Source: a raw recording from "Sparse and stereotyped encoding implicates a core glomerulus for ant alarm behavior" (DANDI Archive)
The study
The authors image calcium in the antennal lobe, the brain's first smell centre, of living clonal raider ants (Ooceraea biroi), and ask how alarm pheromones are represented across its glomeruli and how alike this is between individuals.

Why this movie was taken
It is one of many recordings in the unilateral alarm pheromone set; others used other alarm pheromones, general odorants or paraffin oil (negative control). The worker, 92-99 days into adulthood, expresses GCaMP6s in olfactory sensory neurons (ObirOrco-QF2, 15xQUAS-GCaMP6s; the line also carries ie1-DsRed). 12% 6-methyl-5-hepten-2-one was given from 2.3 to 7.3 s. Right antennal lobe; up is lateral, right is anterior, though the picture may be rotated or mirrored. Left panel: fluorescence, dim planes brightened. Right panel: largest rise among the planes over the first two volumes, black 0% or less to white +185%; falls are not shown. Two-photon, 40 volumes at 0.83 per second, 0 to 47.18 s; 0.385 µm per pixel. Each frame projects 8 of 33 planes (15 µm apart, 35-140 µm deep), so depth is lost. Sideways shifts were cancelled; bleaching and depth drift were not, and movement can cause speckle, patches or bright edges on the right.

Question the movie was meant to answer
Does calcium in the antennal lobe change around the odour pulse, and if so where, when and for how long?

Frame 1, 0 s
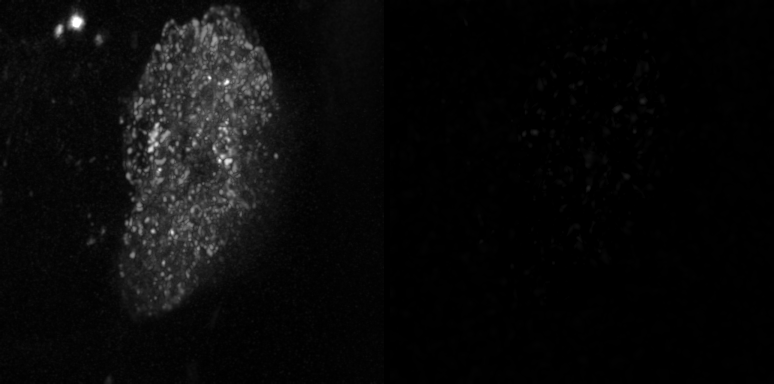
The right antennal lobe is resting in the seconds before the odour arrives. In this worker, olfactory sensory neurons in the antenna send axons into the lobe, where those sharing a receptor generally converge on the same glomerulus; work on this species counts about 500 glomeruli. An odorant opens receptor-Orco channels, spikes travel to the axon terminals, and calcium enters there to drive transmitter release onto projection neurons and local interneurons. Because GCaMP6s is confined to Orco-expressing sensory neurons, the movie reads this input, not the lobe's output.

The terminals' resting fluorescence fills an elongated, sharply bounded lobe packed with granular puncta, with brighter clusters midway along both flanks. That brightness mixes indicator level, axon density and resting calcium, so it does not by itself mark active glomeruli. The few very bright spots outside the lobe are of uncertain origin.

Calcium shows no organised rise: only faint, scattered specks appear, as expected from noise or slight movement, and this volume also helps define the baseline. From 2.3 s, 6-methyl-5-hepten-2-one, an alarm pheromone, will test whether many glomeruli or only a select few are recruited, and how long their input lasts.

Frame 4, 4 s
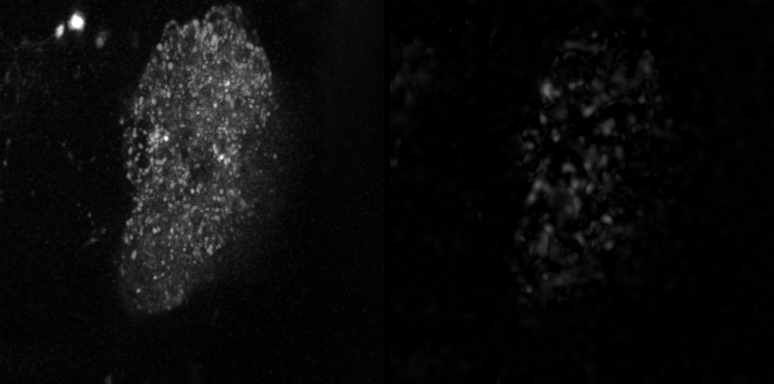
The lobe changes abruptly at odour onset, but much of the change is probably the brain shifting in depth rather than calcium entering sensory terminals. Faint, patchy rises appear across most of the lobe at about 2 s and strengthen by 4 s. Over the same steps the resting puncta rearrange more than they did before the odour: the bright clusters on both flanks lose some spots and gain others, and a thin process beside the bright bodies outside the lobe, already faintly visible at 1 s, becomes clearer. Different tissue has therefore moved into the imaged planes, which would also explain the curved edges and the weak patches beyond the lobe. The ant may be moving in response to the odour or the airflow; the frames cannot say which.

Real input may be hidden in this pattern. The best candidate is a compact, glomerulus-sized patch on one flank of the upper lobe, clear only at 4 s, where the fluorescence itself has risen by about a third. If odour-driven, it should hold its place and grow while the pulse lasts; broad recruitment of glomeruli is not yet shown.

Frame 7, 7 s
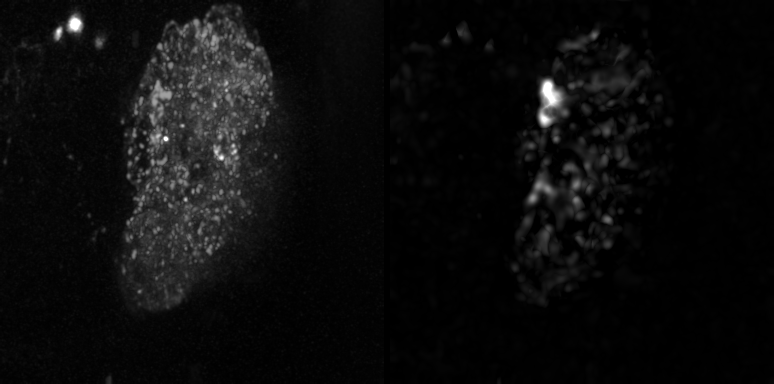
Alarm pheromone is now driving strong calcium entry into sensory terminals in one small region of the lobe. The candidate patch on the flank of the upper lobe held its place and jumped within a single volume, from weak at 4 s to intense at 5 s. Its core reaches the top of the display range, +185%, which could hide further growth there, while a second, adjoining focus below it keeps strengthening through 7 s. The same spot also brightened in the fluorescence itself, the core to roughly twice its resting level, as a smooth cluster among puncta, while tissue around it barely rearranged between 4 and 5 s, so depth drift is an unlikely cause.

The two foci probably represent neighbouring glomeruli, although collapsed depth prevents a count. Sustained receptor-driven spiking would explain a signal that persists while odour flows.

Elsewhere rises remain weak and patchy. A band farther down the same flank roughly doubles between 5 and 7 s, but its fluorescence changes little and the speckle grows too, so it could be weaker input or residual displacement. So far, input looks selective rather than lobe-wide.

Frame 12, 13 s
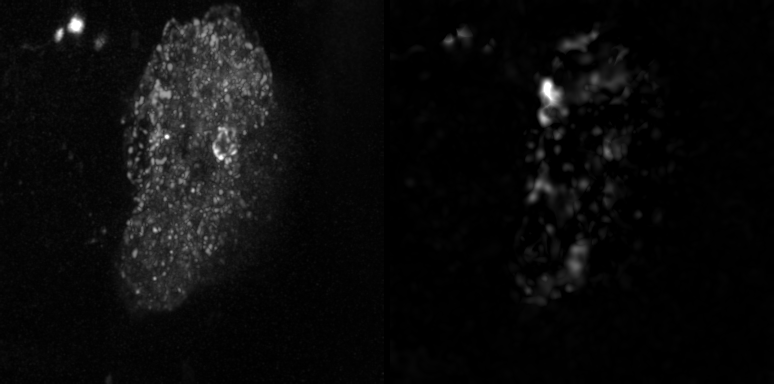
Calcium in the responding sensory terminals outlasts the odour: the twin-focus patch stays high just after the pulse ends at 7.3 s, then declines only slowly, and its brightest core is still at the top of the display at 13 s. The lower focus fades more and its hollow, ring-like outline becomes plainer. In honeybees, sensory axons branch mainly in the outer region of a glomerulus (PMC4148592), so this may be one glomerulus in outline. GCaMP6s decays slowly, but almost 6 s probably also requires lingering odour or continued firing.

A second glomerulus is probably joining late, on the opposite flank. There a ring of puncta brightens steadily from about 8 s, by roughly a quarter relative to its surroundings by 13 s, and becomes a nearly closed outline brighter than it was at rest. Slower odour delivery to less sensitive receptor neurons could delay this input. At 13 s neighbouring puncta look much as they did at 5 s, when the ring was dim, so displacement alone does not explain it.

The brain meanwhile drifts partly back in depth, as the process outside the lobe fades and much of the speckle drops by 13 s. The first patch survives this change. The band lower on its flank weakens, and a late rise near the lobe's lower end remains doubtful.

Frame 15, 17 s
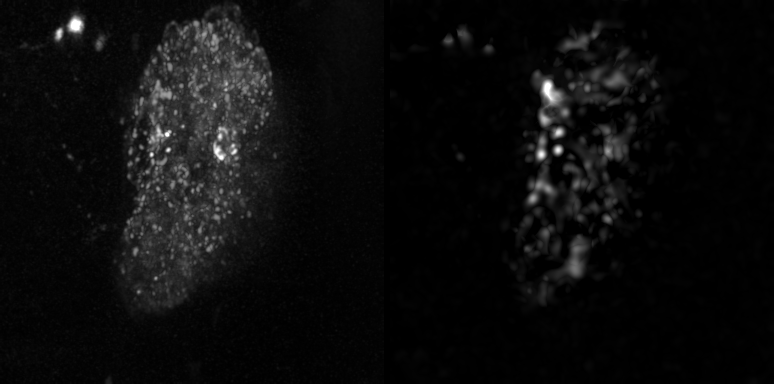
Sensory terminals in the responding patch still hold raised calcium almost 10 s after the odour ended, but they continue to recover slowly: the bright core keeps its place and narrows a little by 17 s, while the hollow lower focus stays weaker. Such a slow decline, through a pause with no new odour, fits lingering pheromone or continued firing better than GCaMP6s decay alone.

The ring on the opposite flank is still gaining brightness relative to its surroundings, so its terminals probably keep accumulating calcium while the first patch declines. The two sites therefore differ in timing as well as place.

Other new rises are probably not recruited glomeruli. Several compact spots just below the patch strengthen mostly between 16 and 17 s, and they match individual puncta that become bright in the resting fluorescence. In the same volume the ring changes shape, its side facing mid-lobe gathering into a few bright pieces, and speckle spreads through the lobe. The brain has therefore probably shifted in depth again, reversing part of the earlier return and inflating some of the apparent rise at the ring. A late calcium burst in the spots cannot be excluded, but the lobe-wide rearrangement argues against it. The diffuse patch near the upper opposite flank rises to 16 s and then dips.

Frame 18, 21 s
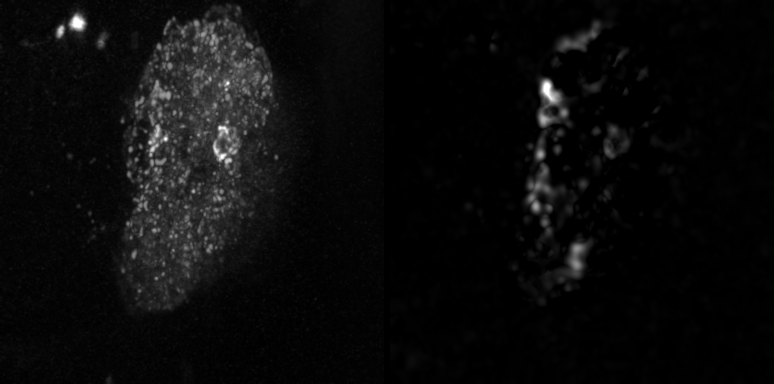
Two regions of sensory terminals now hold raised calcium, almost 14 s after the odour ended. In the patch on the upper flank, the core stays at the top of the display and the lower focus keeps its hollow outline, with little clear decline since 17 s, although saturation could hide a small fall. On the opposite flank, the rise takes the form of a complete ring at 21 s, just when displacement speckle clears, and its puncta are well above their resting brightness. That makes a second, slower glomerulus more likely. Lingering pheromone or continued firing could sustain both; a residual depth offset could also prop up part of the signal.

The brain's second displacement reverses here. The compact spots below the patch peak at 18 s and dim by 21 s as their bright puncta fade. The diffuse upper opposite-flank patch falls from 18 s and is nearly gone at 21 s, and the speckle drops mostly after 19 s, which supports movement rather than recruited glomeruli for both.

Weaker rises persist along the lower flank and at both ends of the lobe. The one near the lower end holds while the speckle collapses, so slow input there is possible, but incomplete return to the baseline depth could also explain it.

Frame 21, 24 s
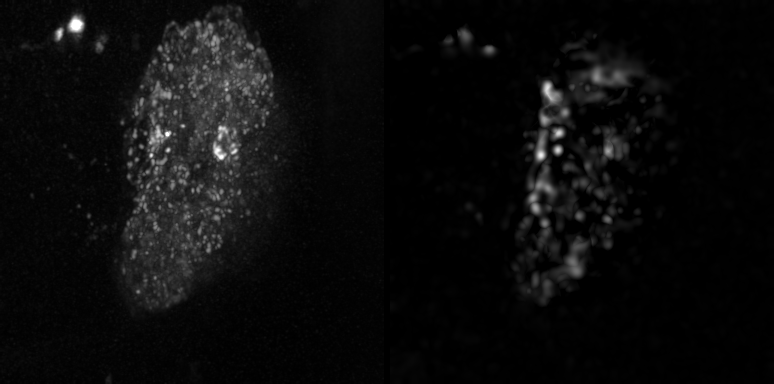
Calcium in the patch on the upper flank is probably recovering a little further, almost 17 s after the odour ended, but the largest change is brief. The core halves between 21 and 22 s, then regains most of that within the next volume, briefly touching the top of the display again, before easing by 24 s. So short a dip fits tissue slipping out of the planes better than calcium leaving and re-entering terminals; only the smaller net fall is likely to be recovery. The hollow lower focus also ends dimmer. The opposite-flank ring, by contrast, keeps its raised brightness relative to its surroundings, so its terminals are not visibly recovering.

That movement looks like a third depth shift, starting by 22 s and still growing at 24 s. The two compact spots below the patch return with their bright puncta, the opposite flank's ring changes shape again, and speckle and a diffuse upper patch spread back. Even the bright bodies outside the lobe show apparent rises by 24 s. The recurrence of much of the 17 s pattern fits tissue moving in and out of the planes better than newly recruited glomeruli, although some late input among these spots cannot be excluded.

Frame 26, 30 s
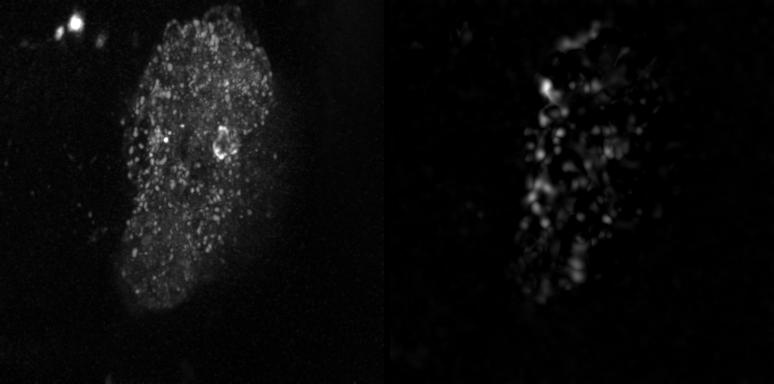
Both responding sites still hold raised calcium at 30 s, almost 23 s after the odour ended. In the upper-flank patch, the core rebounds at 25 s, then eases unevenly to about its 24 s level, while the hollow lower focus dims further and its fluorescence is now close to resting. The lower focus has therefore largely recovered, and the core is recovering more slowly. Lingering pheromone or continued firing remains plausible for the core, but residual displacement could inflate its signal.

The ring on the opposite flank stays more than a third brighter, relative to its surroundings, than at rest. Its apparent rise swells and shrinks with displacement, but the brightness persists when the full ring outline returns at 30 s, so its terminals probably remain active or loaded with calcium.

The third displacement persists until about 28 s, then reverses partly, mostly between 29 and 30 s. The spots below the patch, the diffuse upper patch, the speckle and the apparent rises outside the lobe all fade together. That shared timing again argues for movement rather than newly recruited glomeruli at those places. A band at the lobe's upper margin remains, probably an edge left by incomplete return.

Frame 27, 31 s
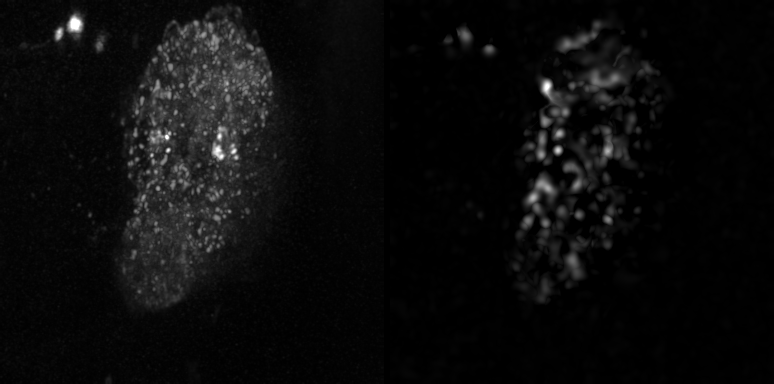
The brain has probably slipped in depth for a fourth time, within a single volume, so the partial return seen at 30 s did not last. The puncta ring on the opposite flank breaks into bright pieces again, yet stays as bright overall relative to its surroundings, as expected if its terminals hold raised calcium and only the imaged slice has changed. Apparent rises come back together at the compact spots below the responding patch, in the diffuse upper patch and at the bright bodies outside the lobe, and a curved arc strengthens mid-lobe. Such widespread, simultaneous changes, repeating an earlier pattern almost 24 s after the odour ended, fit intermittent movement by the ant better than a new wave of sensory input, although the frames do not show what moves the brain.

Sensory terminals in the core of the upper-flank patch still appear to hold raised calcium: the core keeps its place and brightness through the shift. Because this shift did not dim it, depth alone may not explain its lower level since 21 s, and some of that fall could be real recovery. The lower focus is now harder to judge among the neighbouring puncta.

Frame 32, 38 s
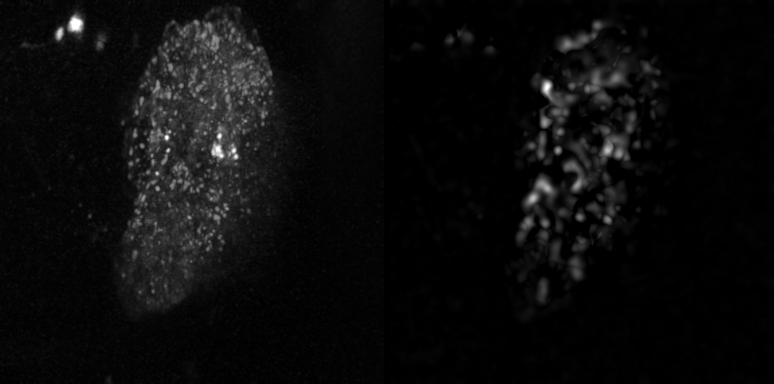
Sensory terminals in the core of the upper-flank patch still appear to hold raised calcium at 38 s, almost 31 s after the odour ended. The core keeps its place and shows no clear fall over these seven seconds, only small wavering. Lingering pheromone or continued firing could sustain such a plateau, but so little decay leaves room for some contribution from lasting tissue displacement. The frames cannot separate the two, so this plateau does not give a recovery time.

The opposite-flank ring also stays bright, at more than a third above its resting level relative to its surroundings, so the slower input there has not visibly subsided.

The fourth depth shift does not reverse. The brain stays displaced through 38 s, and the ring's puncta remain gathered into a few bright pieces. The diffuse upper patch and the apparent rises outside the lobe dip slightly at 38 s, but the puncta do not return toward their resting arrangement. The compact spots below the responding patch are dimmer than at 31 s. The mid-lobe arc weakens and loses its curve at 36 s and returns at 38 s, so it probably reflects small movements rather than sustained input. The band lower on the responding flank holds steady, leaving slow input or displacement possible.

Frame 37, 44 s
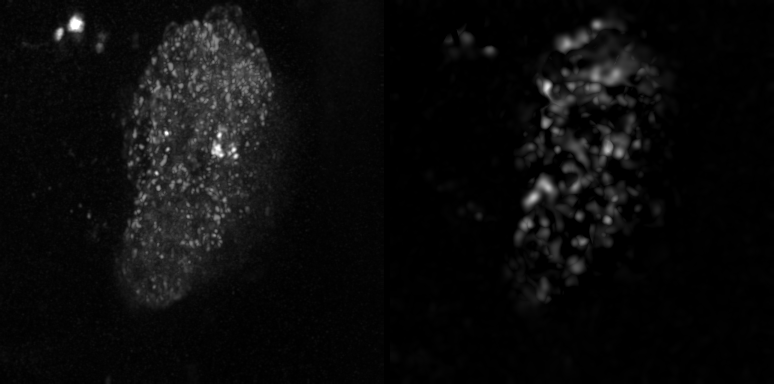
Sensory terminals in the core of the upper-flank patch still appear to hold raised calcium at 44 s, almost 37 s after the odour ended, with at most a slight further decline. The core keeps its place while its apparent rise slips by about a tenth, mostly between 39 and 40 s, then wavers without a trend. Its fluorescence, allowing for the lobe's general dimming, shows no clear net fall, so recovery is very slow here or masked by displacement. The small lower spots beside it fade over the same seconds and the mid-lobe arc breaks up, which a depth change could also explain.

The ring on the opposite flank holds its raised brightness as well. The second site is thus as persistent as the first, which points to a lasting stimulus or lasting firing shared by both sets of terminals, though residual displacement still contributes.

The brain stays displaced throughout. The diffuse upper patch strengthens by 40 s and mostly persists, joined by a row of spots across the upper lobe, while the apparent rises outside the lobe merely fluctuate. The band lower on the responding flank barely changes, so slow input there remains unproven.

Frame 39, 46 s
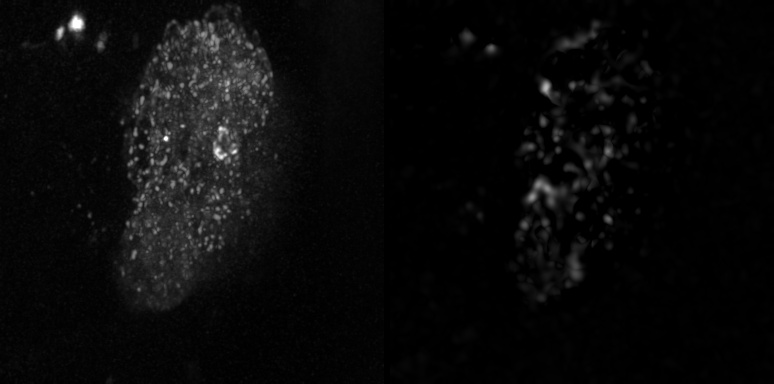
Sensory terminals in the core of the upper-flank patch still appear to hold raised calcium at 46 s, almost 39 s after the odour ended, even as the brain moves back toward its baseline depth. Between 45 and 46 s the opposite flank's puncta re-form their ring, and the diffuse upper patch, the row of spots beside it and much of the speckle collapse together. The core keeps its place and loses about a fifth of its apparent rise, much less than those areas, so part of its signal was displacement and part is probably real, from lingering pheromone or continued firing. The remains of the lower focus fade with the speckle.

The re-formed ring gives a useful check on the second site. Its apparent rise halves with the shift, yet its puncta are still brighter relative to their surroundings than at rest, so a lasting calcium component there is probable too, smaller than it seemed while the brain was displaced.

The return is incomplete: apparent rises persist at the bodies outside the lobe and along its upper margin. The band lower on the responding flank weakens and changes shape during the shift, so at least part of it was probably displacement, with slow input still unproven.

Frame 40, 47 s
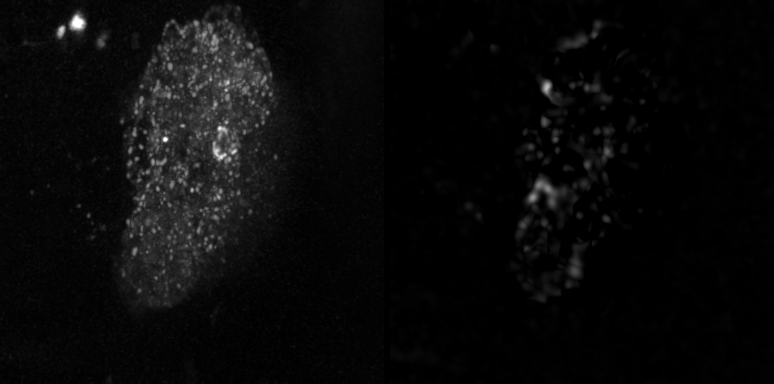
Sensory terminals in the core of the upper-flank patch still appear to hold raised calcium as the recording ends, almost 40 s after the odour stopped. The brain moves closer to its baseline depth: apparent rises at the bodies outside the lobe nearly vanish and the speckle thins, yet the core keeps its place and brightness. That strengthens the case for a lasting calcium component, probably from lingering pheromone or continued firing, although the persisting upper-margin band shows that some displacement remains. The opposite-flank ring is also still brighter than at rest, although little of its apparent rise is left.

The band lower on the responding flank holds its shape and brightness while its surroundings fade, so slow input there is somewhat more plausible than at 46 s, but still unproven.

Overall, this trial shows two likely regions of alarm pheromone input with different timing. The upper-flank patch rises sharply between 4 and 5 s and recovers only partly; the opposite-flank ring builds from about 8 s, around the end of the pulse, and stays raised. Repeated depth shifts could hide weaker glomeruli, and full recovery of the core or the ring was never seen, so the response's duration remains open.

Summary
Odorants open receptor-Orco channels in antennal sensory neurons, and spikes bring calcium into their terminals in the antennal lobe. GCaMP6s reports this input, not the lobe's output. The lobe rested at 0 s. Around odour onset (2.3 s), weak patchy rises appeared as resting puncta rearranged, probably because the brain shifted in depth. One compact patch on the flank of the upper lobe was weak at 4 s, jumped at 5 s and stayed strong in two adjoining foci through the end of the odour at 7.3 s. Its hollow lower focus was close to resting by about 30 s; its upper core declined slowly and was still raised at 47 s. A ring of puncta on the opposite flank brightened later, from about 8 s, reached a plateau near 17–21 s and stayed bright. The brain repeatedly shifted in depth, notably near 17, 22–28 and 31–45 s, with partial returns near 21, 30 and 46–47 s. Most spots that rose and fell with these shifts were probably displaced tissue, not newly recruited glomeruli.

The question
Mostly answered for where and when, not for how long. Calcium very probably rises in sensory terminals of one small region, perhaps one or two glomeruli, on the flank of the upper lobe (posterior and lateral if the stated orientation holds). The 4 to 5 s step is its sharp onset, and 5–13 s its strongest response. A second site, the ring midway along the opposite (anterior) flank, probably responds more slowly: its fluorescence rises by about a third relative to its surroundings and remains raised through several depth positions, including near-matching ones. Both outlast the odour by almost 40 s. Their true duration is unresolved, because full recovery of the core and ring was never seen and some depth offset remained. The lower-flank band and a late rise at the lower end are unproven. Weaker glomeruli could be hidden by movement, and one trial cannot show odour specificity or consistency between ants.

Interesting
1. The upper core stays raised long after the odour, through repeated depth shifts. Lingering pheromone or continued receptor neuron firing could cause this; in flies, sensory axons can also keep raised calcium after an odour ends (PMC5960692). I am moderately sure of some lasting calcium, but not of its size. Measuring odour clearance, recording from the antenna and imaging with a calcium-insensitive reference would separate these causes from drift.

2. The opposite-flank ring brightens seconds after the upper patch and hardly recovers. It could be a glomerulus whose receptor neurons are slower or less sensitive. Confidence is moderate: depth shifts change its shape and inflate its apparent rise, but not its raised brightness. In trials of this odour in two other ants, a ring or cluster on the same flank also brightened late and stayed bright. Single-plane traces, aligned glomerular maps and several concentrations would test this.

3. The lower focus of the patch looks hollow and recovers sooner than the upper core. It could be sensory terminals around one glomerulus's rim, as in honeybees (PMC4148592), beside a second glomerulus with different kinetics. Confidence is low to moderate, since depth is collapsed and drift affects shape. Glomerular boundary staining would help.

4. Depth displacement grows around odour onset and recurs afterwards. The ant may be responding to the pheromone, to airflow, or moving spontaneously. I am fairly sure of displacement, but not of its cause. Filming the body and comparing paraffin oil trials would test whether movement is odour-evoked.

